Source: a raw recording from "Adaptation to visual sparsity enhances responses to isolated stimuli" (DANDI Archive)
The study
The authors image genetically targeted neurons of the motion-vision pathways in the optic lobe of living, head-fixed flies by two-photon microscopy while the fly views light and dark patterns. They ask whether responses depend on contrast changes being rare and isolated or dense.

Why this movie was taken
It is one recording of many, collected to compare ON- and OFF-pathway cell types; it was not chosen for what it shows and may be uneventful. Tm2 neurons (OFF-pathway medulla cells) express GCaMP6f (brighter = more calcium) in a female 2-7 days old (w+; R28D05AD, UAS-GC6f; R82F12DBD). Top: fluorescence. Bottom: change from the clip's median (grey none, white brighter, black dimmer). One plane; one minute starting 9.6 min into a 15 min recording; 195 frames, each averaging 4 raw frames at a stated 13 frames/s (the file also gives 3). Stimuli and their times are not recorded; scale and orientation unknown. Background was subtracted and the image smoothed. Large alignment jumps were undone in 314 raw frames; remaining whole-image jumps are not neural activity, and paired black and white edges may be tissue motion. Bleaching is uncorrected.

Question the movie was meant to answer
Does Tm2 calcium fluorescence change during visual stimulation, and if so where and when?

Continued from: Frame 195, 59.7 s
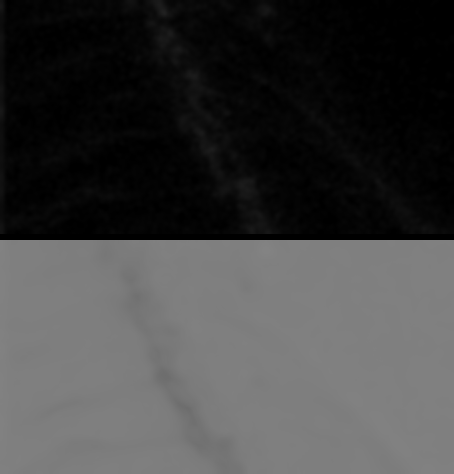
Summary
Tm2 neurons carry signals about local darkening from L2 in the medulla to T5 in the lobula. Darkening depolarises them, and calcium entry brightens GCaMP6f. Here a beaded layer of Tm2 arbors, with neurites on both flanks, is moderately bright and locally variable until 7.7 s. It then falls together to about 40% within 0.9 s and stays low. From about 25 s it climbs gently, then surges: all columns rise about seventeenfold by 27.7 s. A plateau follows, declining slowly at first, faster after about 43 s, and reaching the earlier quiet level by 59.7 s.

Calcium explains this better than focus. At 36 to 40 s the tissue lies nearly where it lay in the first fifteen seconds and shows closely matching beads and neurites, yet the layer is more than ten times brighter than in the quiet period. From 47 to 60 s one section persists while it fades. Small isolated spots hold their brightness through the fall at 8 s, the start of the surge and the last seconds, which argues against changes in light. Depth drift does alter which fine processes appear, especially at 27 to 34 s and 40 to 47 s.

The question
Partly. Tm2 fluorescence clearly changes. Before 7.7 s, separate stretches vary independently: the upper end doubles between about 3 and 6 s while the lower half does not, as local visual drive could produce. The shared fall at 7.7 to 8.6 s has GCaMP6f-like speed. The surge at 26.2 to 27.7 s involves every visible column, and neurites follow the layer by about 0.3 s. None can be tied to vision, because stimulus times are missing, and the plateau far outlasts a usual Tm2 response. Paired pale and dark strips, repeated equal jumps and doubled layers (34.8, 48.3 to 48.9, 55.1 to 55.7 s) are alignment steps or movement. The dimming of the upper end at 32.9 s is a blank border.

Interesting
First, what sustains calcium for over 20 s? Prolonged or rapid OFF drive is possible; in another fly of this dataset Tm2 shows brief peaks and also one elevation lasting about ten seconds. A non-visual depolarisation is also possible. In insects, spreading depolarisation is an abrupt collapse of ion balance with a potassium surge (PMC5579280), but nothing here reports potassium or other cells. Octopamine tunes this pathway in other work (PMC8371135), but I know of no evidence that it causes such a surge. Confidence is low. Recording the field potential and a second cell type, with a calcium-insensitive red marker, would separate these.

Second, the independent changes before 7.7 s may be the most ordinary visual responses here. Small dark spots at known positions would test whether neighbouring columns respond in order.

Third, processes leaving one flank converge on a bundle (clearest at 34.2 and 39.7 s). Tm axons cross the medulla and enter bundles of the second optic chiasm (PMC6797552), so these are probably axons leaving a medulla layer. A depth stack with sparsely labelled single cells would tell.

